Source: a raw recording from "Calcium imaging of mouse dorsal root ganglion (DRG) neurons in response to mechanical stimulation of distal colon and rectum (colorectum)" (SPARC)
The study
The authors keep DRGs connected to the colorectum ex vivo, stimulate the colorectum mechanically (distension, mucosal shear) and chemically (acidic hypertonic solution, inflammatory soup), and map which neurons respond in thoracolumbar and lumbosacral ganglia.

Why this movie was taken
It is one of many recordings collected to survey colorectal afferents, not picked for what it shows. It films an L6 DRG of a male mouse, 20.7 weeks, zymosan group (treatment not explained). VGLUT2 sensory neurons express GCaMP6f (brighter when calcium rises); widefield. Stimulus, from the file name: fluid flow along the colorectal lining; onset not recorded. Only a small share of a ganglion's neurons serve the colon. Top: fluorescence, reduced in size. Bottom: same field, aligned, each spot's rise over baseline relative to its surroundings (black none, white 4%), lightly smoothed; it hides field-wide changes, and focus shifts, movement or debris can light it up. Rings or crescents there during shifts are probably dust. 175 frames, about 35 s (timing taken from this mouse's other recordings); one frame in 12 kept, so brief events can be missed. Scale unknown.

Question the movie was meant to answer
Do any neurons in this ganglion change calcium during mucosal shear, and if so which, where and when?

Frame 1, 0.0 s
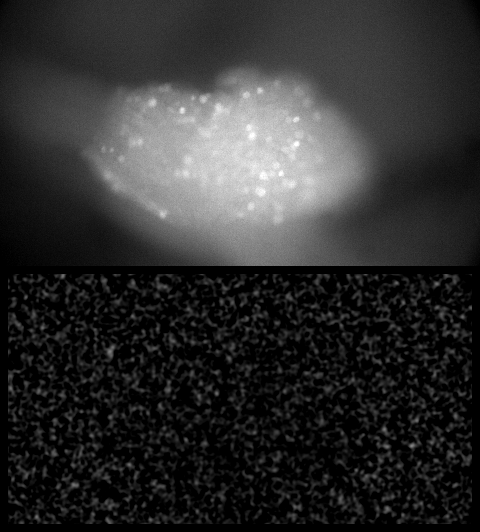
This L6 dorsal root ganglion houses the cell bodies of sensory neurons, each with one axon branch reaching the periphery and the other the spinal cord. A few of them probably supply the colorectum, which remains attached by its nerves. Fluid moving along the lining should deform the afferent endings there. In colorectal afferents generally, mechanically gated channels depolarise the ending, spikes travel to the ganglion, and spikes invading the soma open voltage-gated calcium channels. GCaMP6f would report that as a quick brightening with a slower decay, so the soma serves as a readout of events in the distant gut. The experiment asks which neurons, if any, shear recruits.

The neurons show no convincing calcium response yet. Dozens of round VGLUT2-lineage somata stand out across the ganglion over a diffuse glow from deeper, out-of-focus tissue, but their brightness alone cannot indicate firing: GCaMP expression, resting calcium and depth all contribute. The relative-rise map carries only fine, scattered speckle over both ganglion and surroundings, as noise would. One slightly stronger patch near the ganglion's upper left margin matches no clear soma and needs to persist before it means anything. Whether flow has begun is unknown, so this may not be a true pre-stimulus baseline.

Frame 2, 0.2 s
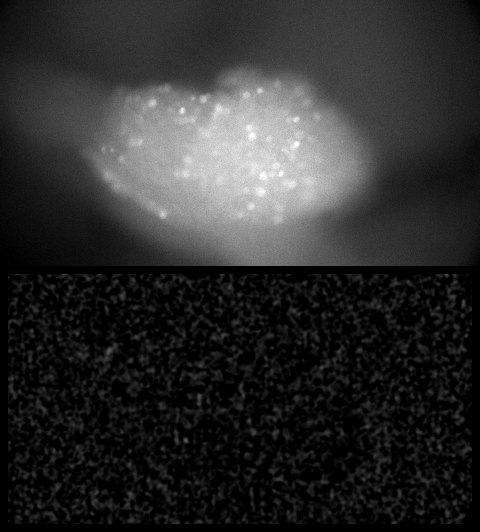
The neurons still show no convincing calcium response, and the same somata stand out at much the same brightness as before. An interval of 0.2 s is long enough for GCaMP6f to begin brightening after a burst of spikes, so a strongly recruited soma could already have started to rise. None has clearly done so, though weak or sparse firing could be lost in the noise.

A few tiny marks now rise slightly above the speckle in the left-central ganglion, one lying close to a small group of visible somata. They are faint, some are drawn out in the same direction, and they are seen only once, so a slight tissue shift at cell edges is as likely as calcium entry. The patch near the upper left margin remains, but is weaker and still matches no clear soma, which makes a neuronal source unlikely. With flow onset unknown, this quiet cannot be read as insensitivity to shear.

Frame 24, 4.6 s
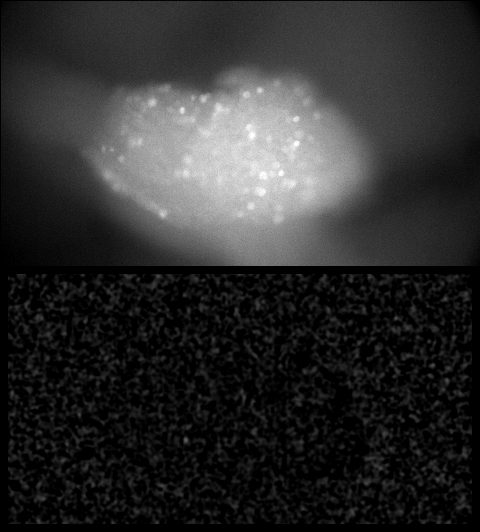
The neurons stay quiet over these 4.4 s: the somata hold their brightness, and none shows the quick climb and slower decay that a spike burst would be expected to produce. GCaMP6f signals usually last long enough that a strong response should have been caught here, though a weak one would be lost in the noise.

One correction: the tiny mark in the left-central ganglion was not a one-off. It recurs through the interval, faint and without clear growth, and appears to overlie a soma in the small group there. That cell may have calcium slightly above its own baseline, perhaps from low ongoing firing or activity before filming. A slight alignment error at the bright cell's edge, or a fixed camera pixel, fits a steady mark as well. It shows no onset to link to shear. The upper-left patch and the other marks have faded, which argues against sustained neuronal signals there.

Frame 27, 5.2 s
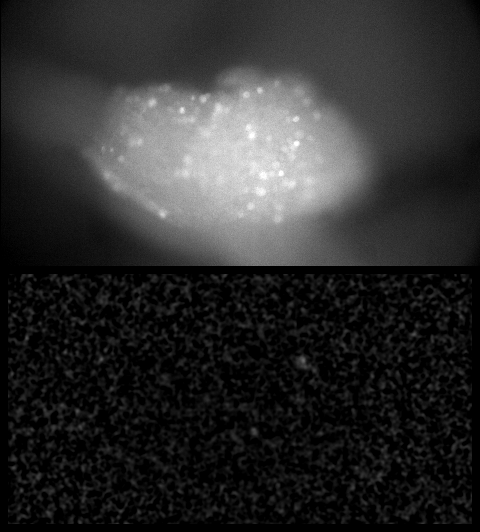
One soma-sized region of the ganglion now rises in relative fluorescence: the first candidate for a calcium response. It lies near the upper right margin beside faint, blurred somata, shows its first trace at 5.0 s and stands clear of the speckle at 5.2 s. A spike burst opening somatic calcium channels could raise GCaMP6f that quickly, and a neuron away from the focal plane would look blurred.

The rise follows a mechanical event. The whole ganglion shifts slightly from about 4.4 s, jerks sideways by roughly a tenth of a soma's width at 4.8 s and settles at a new position. Flow starting in the attached colorectum could tug the nerve like this, so the jerk probably marks stimulus onset, although no flow record confirms it. The same movement could also create false brightening, so the candidate needs to last and then fall while the tissue stays put.

A smaller mark right of centre, beside a cluster of bright somata, has hovered above the speckle since the start, so it has no onset here. The left-central mark fades just after the jerk, which favours a small offset over firing.

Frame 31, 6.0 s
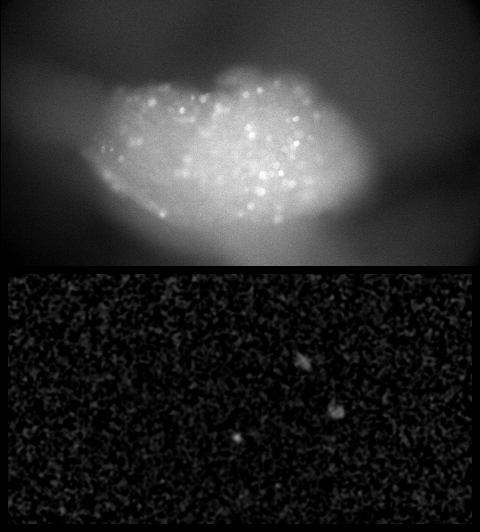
Three probable neurons are now raising calcium, and their staggered starts suggest separate recruitment. The upper-right signal persists and strengthens after 5.2 s, which favours a blurred soma over a brief shift. Two more, one on the right flank and one near the centre, are faint at 5.6 s, clear by 5.8 s and still rising at 6.0 s. Both lie in diffuse glow without a sharp soma, so they too may sit away from the focal plane. In another shear recording of this ganglion, focused at a different depth, round soma-sized signals light at these same three places, again with the upper-right one first, which makes dust an unlikely source.

The tissue remains displaced after the 4.8 s jerk, and two compact bright spots on the lower margin light up from about 5 s, as misaligned edges would. Most bright somata stay quiet, so displacement alone does not explain three soma-sized rises.

Sustained spiking, with calcium entering faster than it is cleared, would produce such climbs. Conduction delay alone probably cannot explain lags of about 0.4 s; different thresholds or receptive fields reached at different times could. If the jerk marks flow onset, shear is the likely trigger, but no decay has appeared yet.

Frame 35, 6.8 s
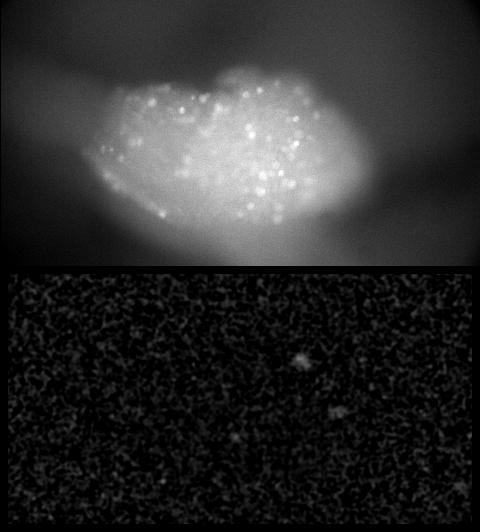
Two of the three probable neurons now appear to be clearing calcium, while the third holds its rise. The central cell dims steadily from 6.2 s and is only just above the speckle by 6.8 s. The right-flank cell stays strong to about 6.4 s, then fades. A climb of a few tenths of a second followed by a slower fall is what GCaMP6f should show after a short spike burst, as calcium is pumped out or taken up by organelles, so both now look more like neuronal transients. The right-flank notch also fills in by 6.4 s, which weakens the dust explanation, although its outline keeps changing.

The upper-right cell, the first to rise, remains elevated for at least 1.6 s, so it is probably still firing or took in more calcium. These differences could reflect transient and sustained responses to one stimulus, but without flow onset this is a guess. No further soma convincingly joins them. A faint patch at lower right lies outside the ganglion, so is not a soma there.

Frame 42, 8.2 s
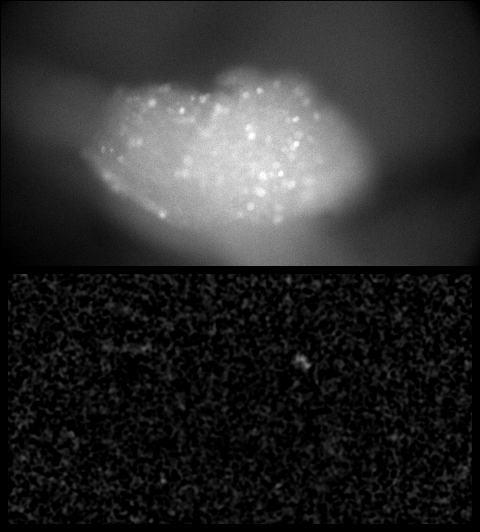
Two of the three probable neurons have returned to about baseline, while the upper-right one stays elevated. The central cell is almost lost by 7.0 s and at speckle level by about 7.8 s; the right-flank cell fades through 7.2 s and is gone by 7.6 s. Each rise and fall took roughly 2 s, as expected if a brief spike burst ended and the soma then cleared its calcium.

The upper-right signal has lasted about 3 s. It peaks near 6.4–7.0 s and sags by about a fifth by 8.2 s, as a slowly adapting neuron would if it kept firing at a falling rate. Its outline becomes notched from about 7.8 s and a thin curved edge lies beside it at 8.2 s, so slight movement may distort its shape, but the ganglion as a whole makes no new lasting shift that would explain a signal held this long.

A dark patch crosses the left ganglion from 7.6 s, then a faint streak forms along its upper left border. These do not look like somata. No new neuron is convincingly recruited, and the link to shear rests on timing alone.

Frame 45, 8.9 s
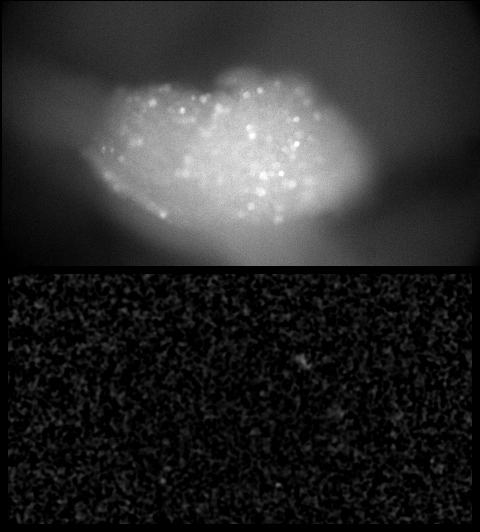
The upper-right neuron keeps its calcium raised, now nearly 4 s after it began. Its signal is compact at 8.4 s and slightly smaller through 8.6 and 8.9 s, continuing the slow sag from its early peak. Continued spiking at a lower rate, with calcium entry only a little behind removal, would explain this better than firing that has stopped, since the right-flank cell lost its signal in about a second. The curved edge beside it fades and the patch is somewhat elongated, so movement may still alter its outline.

Two tiny marks along the ganglion's lower margin each overlie a compact bright spot. They lit within about a second of the 4.8 s jerk and have stayed lit while the tissue has stayed displaced. Such spots exaggerate alignment errors, so these marks track tissue position and are not neuronal responses.

The streak in the left ganglion disappears by 8.6 s, as a passing shift would. A faint, diffuse patch at the right-flank cell's place at 8.9 s could be the start of renewed calcium entry, but one frame cannot show it.

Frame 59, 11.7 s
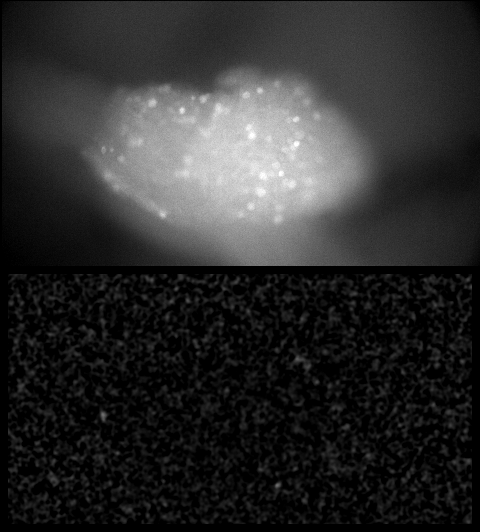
The right-flank cell fires again, and the faint patch at 8.9 s was the start of a second transient. Its signal is clear by 9.1 s, strongest around 10.1 s, weaker by 10.7 s and close to the speckle by about 11.5–12 s. A repeat at the same place while most neighbours stay quiet favours a soma receiving two spike bursts over passing dust. Uneven shear or gut movement could re-excite one ending, but spontaneous bursts are equally possible.

The upper-right signal declines further, with a partial recovery near 9.9 s, and is a weak, broken patch by 11.7 s, yet it never reaches baseline. Firing at a reduced and uneven rate fits this better than simple clearance after spiking ended.

A new mark over compact bright spots at the left tip climbs steadily from about 11.3 to 11.7 s. Calcium entry into a small cell is possible, though this spot also sits on a sharp tissue edge. The lower-margin marks remain lit without transients, as a lasting offset would leave them.

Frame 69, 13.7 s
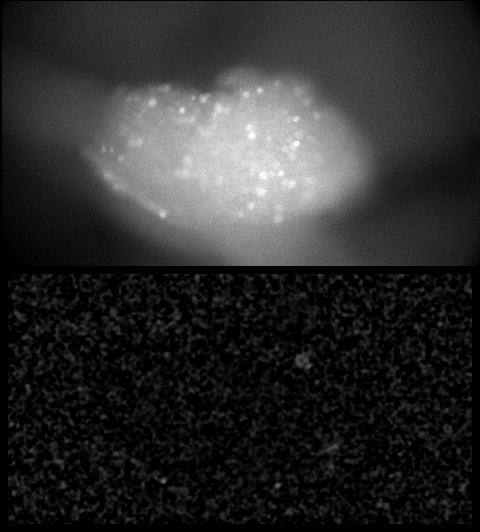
The upper-right neuron appears to be taking up calcium again. Its signal lingers at about half its early peak to 12.9 s, strengthens by 13.1 s and becomes a fuller, soma-sized patch by 13.7 s. Spiking that speeds up, with calcium entering faster than pumps clear it, would explain this, so the earlier decline was a lull within one long response.

The left-tip mark peaks at 11.9–12.3 s, fades at 12.7 s and is largely gone by 13.1 s. Its smooth rise and fall over about 2 s resembles a calcium transient in a small or partly visible soma. However, a compact spot among the lower right somata flickers for about half a second at 12.1 s, at the same moment, and two distant edges brightening together could equally be a small tissue movement.

A faint oblique streak at 13.7 s lies on the right flank but several soma widths below the cell that fired there, whose own place is at baseline. It is therefore not a third rise in that cell. The two lower-margin marks still look like misalignment. Shear remains the probable drive only if the 4.8 s jerk was flow onset.

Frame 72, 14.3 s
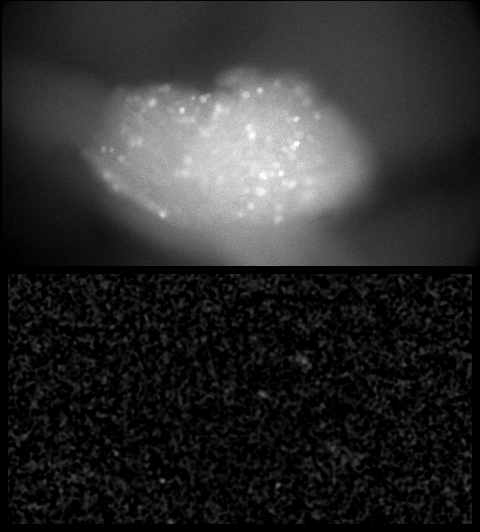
The upper-right neuron holds its renewed calcium rise: its signal stays near the level reached at 13.1 s through 13.9 and 14.3 s, and only its outline becomes more drawn out. Continued firing with calcium entry matching removal would explain this plateau. The irregular outline leaves some local movement possible.

A small signal beside a pair of bright somata emerges at 14.1 s and is clearer at 14.3 s. It lies clearly apart from the central cell that responded at 6 s, so it would be a different neuron. In a distension recording of this ganglion a compact signal lights at this same place, which makes a responsive soma here plausible, but it needs to last and then decay.

On the right flank, the streak dissolves by 13.9–14.1 s and a broader, patchy glow appears by 14.3 s, well below the right-flank cell's own position. That cell stays at baseline. The lower-margin marks persist, and another bright spot on that left edge joins them from 14.1 s, which fits a slight tissue shift better than several neurons firing.

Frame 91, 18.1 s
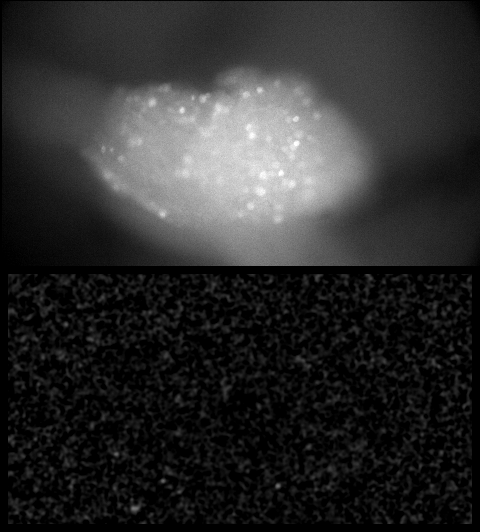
The upper-right neuron lapses and then fires again. Its plateau lasts to about 15.5 s, then its calcium falls over roughly 1.5 s to baseline, where it stays from about 16.7 to 17.5 s. By 17.7–17.9 s the soma-sized signal is back at the same place, weaker at 18.1 s. A pause in spiking, during which pumps and organelles clear the soma, followed by a new burst would explain this. The tissue stays in its displaced position throughout, so the gap is hard to attribute to displacement, which argues that this signal reports calcium.

The broad glow low on the right flank lasts to 15.5 s and disperses after 16.1 s; it never covered the right-flank cell, which stays quiet. A dark patch crosses the left ganglion near 16 s, so this glow may be a tissue or focus effect.

The small signal beside the paired somata falls through 14.9 s and flickers once more near 15.6 s, brief enough to be weak firing or jitter. A new lower-left mark wanders beyond the ganglion's edge, as debris would, not a soma.

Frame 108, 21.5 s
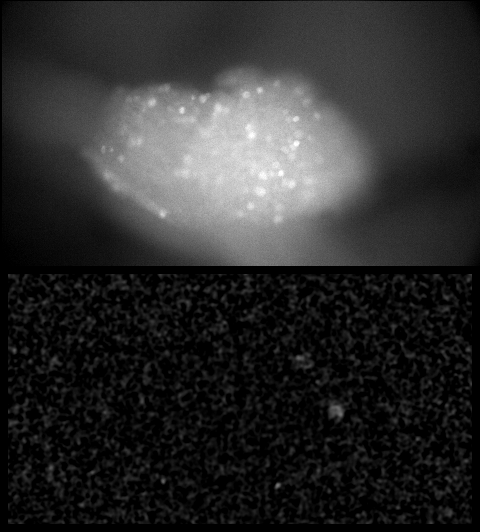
The right-flank neuron takes up calcium in a third transient. Its signal is indistinguishable from speckle through 20.9 s, begins to rise at 21.1 s and forms a compact, soma-sized patch by 21.5 s. A fresh spike burst could load the soma that quickly. Repeated rises at the same place, separated by returns to baseline, favour one cell over passing dust, although decay is still to be seen. The left ganglion stays at speckle level, so a broad shift is unlikely.

The upper-right neuron stays active after its pause near 17 s: a moderate signal continues from 17.7 s, nearly vanishes at 20.1–20.3 s, strengthens by 20.7–20.9 s and turns patchy by 21.5 s, which fits intermittent firing. It was already on well before the right-flank cell rose, so this is not a repeat of their closely timed starts at 5–6 s.

The left-tip mark brightens a second time around 19.5–20.1 s, and the spot in the lower right cluster flickers with it at about 19.6 s. Their repeated coincidence could mean a shared drive, but also a shared movement. The lower-margin marks persist unchanged.

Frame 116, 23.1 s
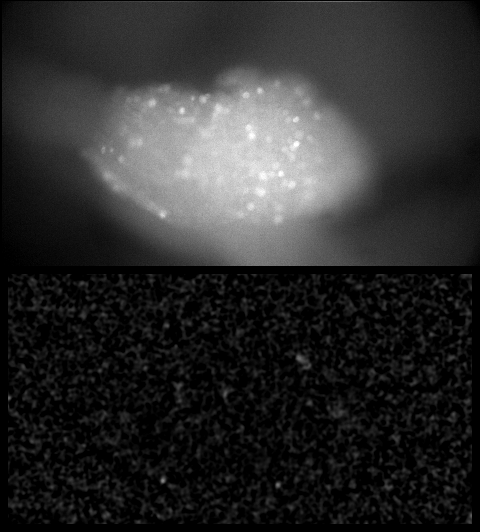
The right-flank neuron completes its third transient, supplying the decay that was missing at 21.5 s. Its signal stays compact and strong through about 22.5 s, dims by 22.9 s and is only a diffuse trace by 23.1 s. Spiking probably kept calcium entry in balance with removal for about a second, then slowed or stopped, letting pumps and organelles clear the soma. The duration is again roughly 2 s, as in its earlier transients, which strengthens the case for one deep cell receiving repeated spike bursts.

The upper-right neuron does not follow it down: its signal persists and becomes slightly more defined by 22.9–23.1 s, though elongated. Two cells changing in opposite directions fits separate firing better than a shared focus change, but the oblique shape leaves local movement possible.

Faint, irregular marks near somata in the upper left-central ganglion are too weak to count as recruitment, and the lower-margin marks persist. Flow onset is still unknown, so spontaneous bursting remains as plausible as shear.

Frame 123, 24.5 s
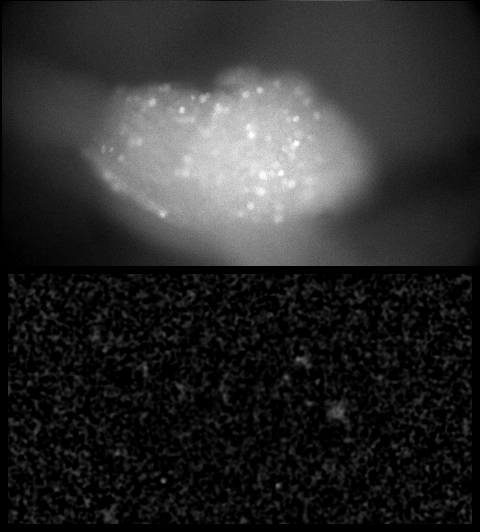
The right-flank neuron is taking up calcium in a fourth transient before its third has fully cleared. Its signal falls to about a third of its peak by 23.5–23.7 s, where it is hard to see, then climbs from 23.9 s to a compact, soma-sized patch by 24.1 s and keeps strengthening through 24.5 s. A new spike burst adding to residual calcium fits this. It starts about 3 s after the third, much like the gap between its first two, whereas a far longer gap separates the second from the third. Such irregular bursting could reflect uneven deformation of one gut ending or the cell's own excitability; the movie cannot distinguish them.

The upper-right signal dips from its 23.5 s high, becomes arched from 24.1 s and partly recovers by 24.5 s. Slower firing could explain this, though its shape still allows movement. The two cells' unequal courses argue against a shared focus change.

A tiny mark just below the upper-right cell and another in the upper left-central ganglion have both brightened gradually over the last few seconds, without a sharp onset. The lower-margin marks remain without transients.

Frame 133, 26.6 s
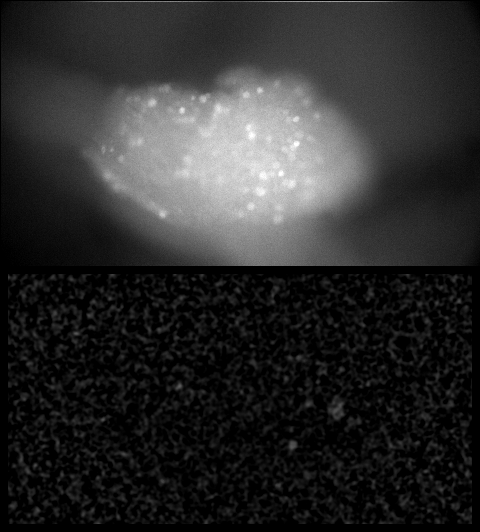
The right-flank neuron holds its fourth calcium rise longer than the earlier ones, then begins to clear it. Its compact signal stays strong from 24.5 to 26.4 s and is weaker and patchier, but not gone, at 26.6 s. Counting from 24.1 s, that is about 2 s of high signal against roughly 1 s in the third transient, so this spell of firing was probably longer, with calcium entry balancing removal until spiking slowed. The uneven final shape leaves some movement possible.

The upper-right neuron's signal falls to a trace at 24.9–25.1 s, returns at 25.5–25.7 s and is weak again by 26.6 s, as intermittent firing would allow.

A compact mark at 26.6 s in the lower right cluster is the same spot that flickered near 12.1 and 19.6 s. A cell firing briefly is possible, but both lower-margin marks, which have tracked the tissue's displacement since the 4.8 s jerk, dim in the same frame, so the ganglion is probably beginning to move back and this could be misalignment. The left-central mark is brighter than it was at 21 s, a slow climb unlike the quick onset of a spike burst.

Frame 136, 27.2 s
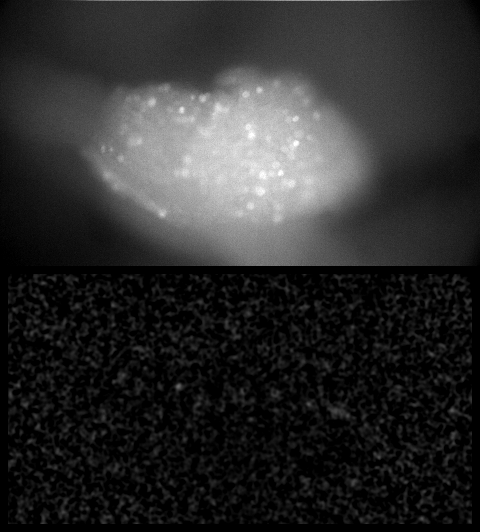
The ganglion moves back, and the right-flank neuron is still clearing calcium. The tissue shifts by a small fraction of a soma's width at 27.0–27.2 s, and both lower-margin marks, lit since the jerk at 4.8 s, go out with it. If that jerk was flow starting, this is probably flow ending, about 22 s later; no flow record confirms it.

The right-flank signal stays at about half its peak through 26.8–27.2 s and draws out into a faint, oblique trace. Its fall began at about 26.4–26.6 s, before the larger shift, which fits spiking that slowed and pumps and organelles removing calcium; the stretched outline suggests that the shift adds to the change. The upper-right signal remains as a weak trace, brightest at 27.0 s, so that cell may not yet have stopped.

The mark on the lower right cluster is strong at 26.8 s and falls through 27.0 s, briefer than the right-flank cell's transients. The left-central mark stays compact throughout, and a fainter one persists just left of the right-flank cell. Low ongoing firing is possible in both, but neither shows a clear onset.

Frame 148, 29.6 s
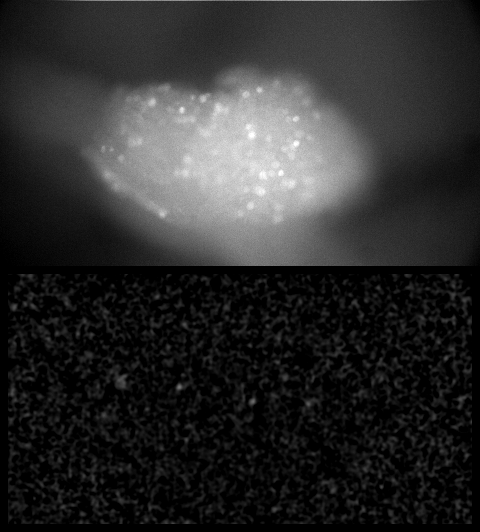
Both main candidates fall quiet once the ganglion has moved back. The upper-right neuron's remaining signal declines through 27.4 s and reaches baseline by about 27.8 s, and the right-flank neuron's last traces disperse by about 29 s without a fifth rise. Calcium removal after spiking stops would take about this long. If the shift at 27.0–27.2 s was the end of flow, loss of the stimulus explains the silence, but this rests on the tissue's movement alone.

A patchy, soma-sized signal emerges in the upper left ganglion at 29.2 s, peaks at 29.4 s and is slightly weaker at 29.6 s, as calcium entry during a spike burst would allow. Diffuse patches also flickered near this place in the first seconds, and one lies at the ganglion's edge at 27.6 s, so drifting debris or movement is equally plausible.

A small mark on one of the paired bright somata near the centre starts at about 27 s with the shift and strengthens to 29.6 s; misalignment of a bright cell or weak calcium entry would both fit. The left-central mark continues its slow brightening, and the one left of the right-flank cell persists.

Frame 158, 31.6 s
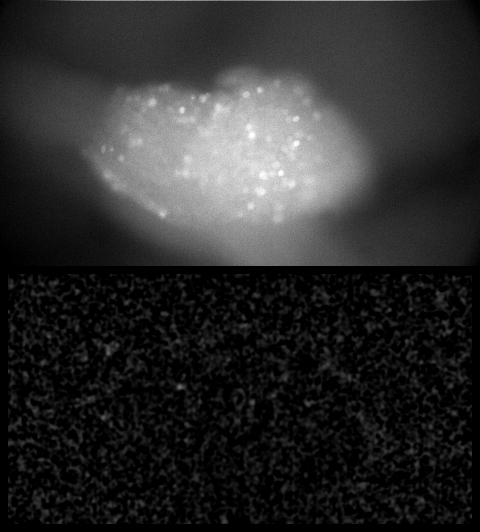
The previously active neurons stay quiet: neither the right-flank nor the upper-right cell shows a new compact calcium rise, so firing in both has stopped or become too sparse to detect. The upper-right cell has now been silent for about 4 s, much longer than its pause of about 1 s near 17 s, as expected if its drive ended when the ganglion moved back at 27 s. The right-flank cell has been silent for less time than its longest earlier gap.

The patch in the upper left ganglion dims to about half by 30.0 s and is near the speckle by 31.0 s, a decline much like those of the right-flank cell. A single transient in a blurred cell is therefore possible, but another patch brightens at the ganglion's edge at 31.2–31.6 s, so debris or movement remains an alternative. The mark on the paired central somata persists at a reduced level.

From 31.0 s, a dark patch and faint, diffuse brightening along the right margin form an oblique band by 31.6 s, better explained by a slight tissue shift than by several neurons. The left-central mark reaches its brightest at 31.2 s, still without a quick onset, while the one left of the right-flank cell weakens.

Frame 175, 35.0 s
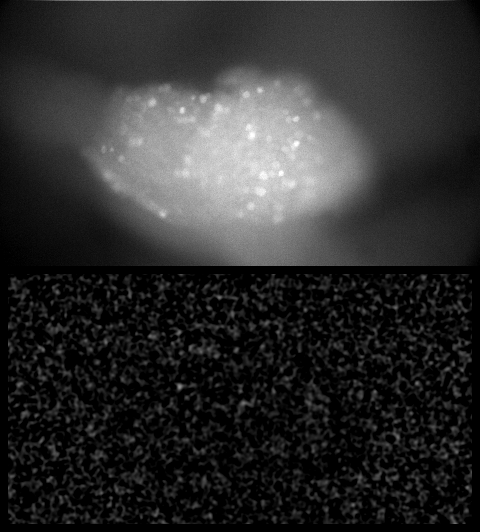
No neuron produces a new, convincing transient before the recording ends. The right-flank and upper-right cells stay at baseline after 31.6 s, so firing remains stopped or too sparse to detect. The right-margin band breaks up by 32.2 s, as a passing tissue shift would.

A tiny mark just below the upper-right cell, distinct from the one left of the right-flank cell, is strongest at 33.8–34.6 s after a slow climb over many seconds. With the left-central mark, which stays high, and the one on the paired central somata, it forms a small set of late, slow rises. Bright somata as a group do not sharpen, so general refocusing is unlikely; slow calcium accumulation or gradual local movement could explain them. The whole field dims briefly near 33 s, so changes then should not be read as firing.

Overall, the right-flank cell's four rises and falls and the upper-right cell's long, fluctuating signal are the best evidence for neuronal activity. The upper-right signal appears only between the ganglion's shifts at 4.8 and 27 s, which ties it most closely to the probable stimulus; the central transient is single. The flow itself is not recorded, so spontaneous firing cannot be excluded for any one burst.

